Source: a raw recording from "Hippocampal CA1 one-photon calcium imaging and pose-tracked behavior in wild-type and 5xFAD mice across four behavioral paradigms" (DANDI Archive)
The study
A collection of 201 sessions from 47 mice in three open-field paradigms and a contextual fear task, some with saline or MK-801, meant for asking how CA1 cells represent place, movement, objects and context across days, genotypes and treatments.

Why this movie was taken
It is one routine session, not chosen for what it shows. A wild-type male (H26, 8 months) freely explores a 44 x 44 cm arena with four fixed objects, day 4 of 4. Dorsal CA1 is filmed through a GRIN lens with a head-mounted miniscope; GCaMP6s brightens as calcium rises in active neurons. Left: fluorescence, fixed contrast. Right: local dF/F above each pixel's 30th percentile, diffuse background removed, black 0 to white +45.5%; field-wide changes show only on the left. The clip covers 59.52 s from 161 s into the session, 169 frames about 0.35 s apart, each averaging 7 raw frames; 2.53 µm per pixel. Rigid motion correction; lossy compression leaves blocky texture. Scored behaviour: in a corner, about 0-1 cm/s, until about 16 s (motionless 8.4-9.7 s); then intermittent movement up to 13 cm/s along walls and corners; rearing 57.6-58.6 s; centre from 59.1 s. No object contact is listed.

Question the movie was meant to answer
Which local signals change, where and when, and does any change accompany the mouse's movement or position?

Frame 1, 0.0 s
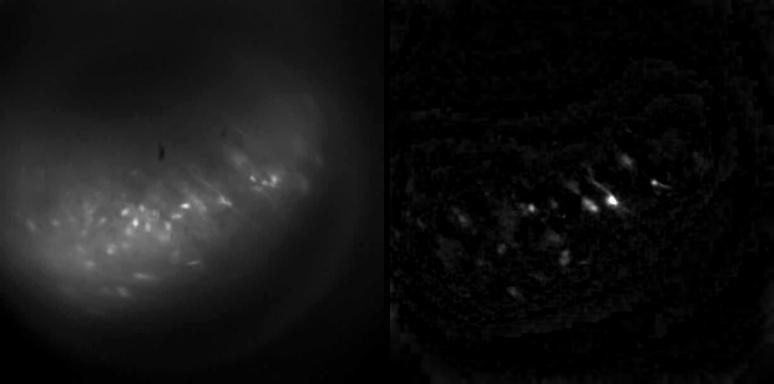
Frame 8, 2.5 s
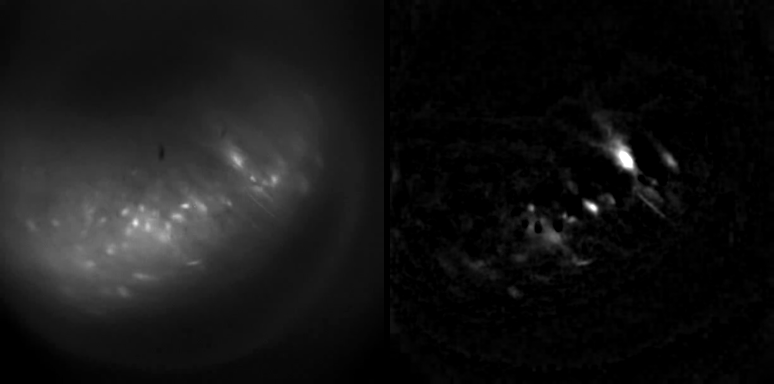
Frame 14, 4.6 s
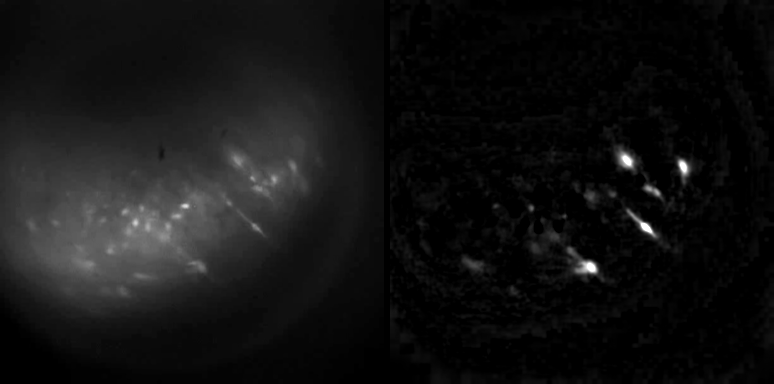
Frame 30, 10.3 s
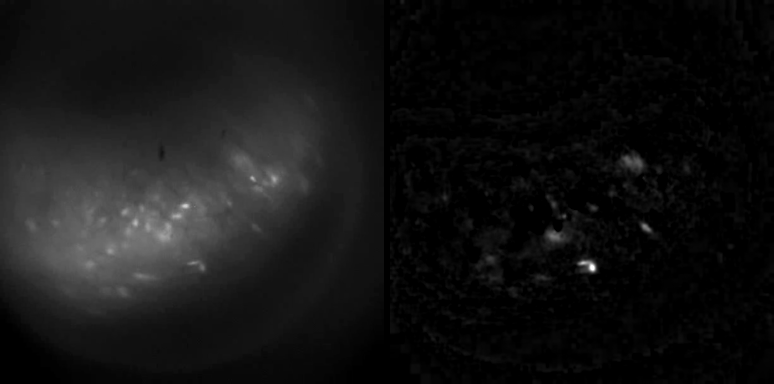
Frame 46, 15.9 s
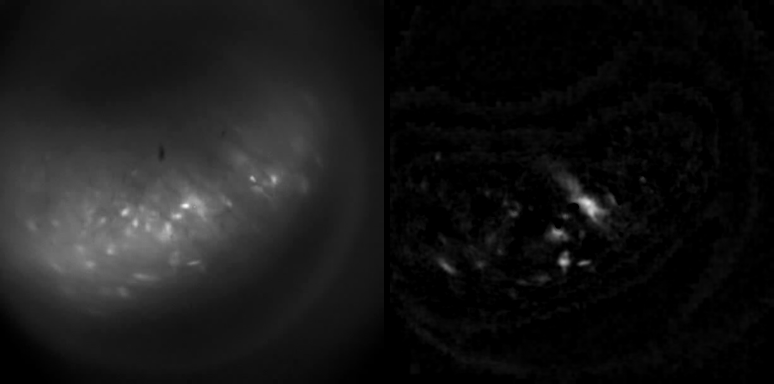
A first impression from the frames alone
A bright body fires at the outer end of a dendrite track used by several cells, with its process pointing back toward the cell layer. Seen: at 59.2-59.5 s a saturated body lights well outside the layer, and its process tapers back toward it, opposite in direction to the processes at 26.6, 30.1 and 37.2 s. It ends at a small soma that is lit many times from about 19 s on. Nearly the same track lights with the bright end at the layer side at 0.0 s, as a plume from the small soma at 28.0 s, and as a thin process in line with it at 53.9-54.2 s. The plume of the neuron saturated at 36.5-37.2 s also reaches about the same outer spot. Inference: either a neuron displaced into the dendritic zone (interneuron or ectopic pyramidal cell) overlaps a bundle of apical dendrites, or one cell had a local distal dendritic calcium event with little somatic response. The first is likelier. The second would be a rare view of compartment-restricted dendritic activity in a freely moving mouse.

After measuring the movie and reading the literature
Bright "dendrite tip" is a separate nerve cell
A bright spot in the mouse hippocampus that might have been the far end of another cell's dendrite is very probably a separate, rarely active nerve cell, because it flashed once in each of two recordings three days apart with the same shape, and no cell in the crowded row lit up with it both times.

What cannot be settled comes first. The movie has no depth or cell markers, so the neuron's class and whether it truly lies outside the layer are untested. The order in which body and process light is hidden by the 0.35 s frames. One test went against my first reading: in an unselected survey of 53 event sites, neighbours do not mostly point the other way (14 upper left, 29 in between, 10 lower right), unlike my 24 hand-chosen events. I withdraw 'opposite to its neighbours' and keep only that this process is one-sided toward the lower right in 2 of 2 events.

What is seen: at 59.2-59.5 s a soma-sized body lights with a process tapering from it toward the crowded cells, about 61 MAD-units above baseline. The process does not end at the small soma named by the first reader; it ends or forks about 19 µm beside it. Other cells' processes do overlap or run beside it: at 0.0 s within about 1-3 px in the middle stretch, and on day 1 in frames 121-132. So several cells share the track in projection.

Is the body another cell's dendrite tip? The same mouse, three days earlier, shows one more event of the same body, at the same place to about 0.5 px, with the same curved process. Searching the whole field for anything that switches on in both events leaves the body and its own process, plus one distant peak near threshold. No layer soma lights with it both times: two cells fired at or just after the day-1 event but not at the day-4 one. The small soma has 20 onsets over both movies and 0 fall within one frame of a body event. At the day-4 event it was already lit, so the evidence is its onsets, not its silence. A separate neuron is therefore best supported, about 95%, from 2 events in 1 mouse.

Two measurements remain awkward. The mid and far process decay no faster than the body (0.47 and 0.48 against 0.36 two frames after the peak), and the process-only correlation across days barely beats its null (0.32 against 0.28). Overlapping neighbours may explain both, but this is not shown. A parent soma that is out of focus or silent is not excluded.

The nearest opened work images dendrites and somata in CA3 with two-photon microscopy (PMC13475495). The record says nothing of this cell. Neurons outside the pyramidal layer are ordinary in CA1, so this is a single example of a known kind, and the exciting reading, a local dendritic event, is not supported.

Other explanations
1) Distal dendritic event of a layer cell: about 3%. For: other cells' dendrites overlap the track; process decay is not faster than the body's. Against: 0 of 20 small-soma onsets with the body; no layer soma with an onset in both events; soma-sized body with the process widest at it; when the overlapping day-1 cell fired strongly the body reached only 4.4 units. A parent soma that is silent or out of focus is not excluded.
2) Outer soma plus a separate dendrite lit together by chance: about 2%. Against: same pair, same shape, in 2 of 2 events.
3) Artefact of compression, registration or dF/F: below 1% for the body's existence. Seen in the left panel with its 30th percentile subtracted, 61 and 51 MAD-units on two days.
4) Projection, rather than true displacement, makes the cell look outside the band: not excluded, and it needs depth information the movie lacks.
5) Link to rearing, place or movement: 2 events, not testable.

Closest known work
Nearest opened: PMC13475495 (passages), two-photon imaging of soma and apical dendrites in CA3 pyramidal cells. It finds most events widespread, with some distal dendritic spikes of weak somatic signal, and its introduction calls localized dendritic signals in CA1 relatively rare. It differs in area, method and head fixation, and bears on the rejected rival.
PMC10153397 (opened, passages): CA3 soma and dendrite imaging in which dense labelling makes most ROIs overlap; same overlap problem.
PMC12157530 (opened, passages): interneurons outside the pyramidal layer in CA1 slices; not in vivo dendrite imaging in the passages read.
PMC8123538 and PMC11025973: not opened, seen in search results; CA1 interneurons of stratum oriens and radiatum.
Displaced pyramidal cells in rodent CA1 are recalled, not found: checks returned no such paper, in a search that covers part of the literature. What is left as new: only this individual example.

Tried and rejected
Tests that cannot be run here, or came out against: (a) cell class and true depth: no z-stack or marker; (b) onset order at the raw frame rate: each frame averages 7 raw frames (0.35 s), so it is untested which lights first, body or process; (c) source extraction on the full session: only two one-minute excerpts; (d) direction against neighbours: positive in 24 hand-chosen events, not in 53 unselected sites, so withdrawn; (e) process decay: not faster than the body; (f) cross-day process correlation: 0.32 against null maximum 0.28. The band-axis line has 29 px residual spread (about 72 µm), so 'about 113 µm outside' is approximate. The first automatic survey was dominated by crowded neighbours. A check returned no output and was redone as a check.
Could the processing have made it? Averaging hides order within 0.35 s. One-photon projection can overlay cells at different depths and is the main limit on 'outside the layer'. The excerpts give too few events for firing rate or behaviour. The right-panel filter sets its baseline per clip, but the signal is also in the left panel.

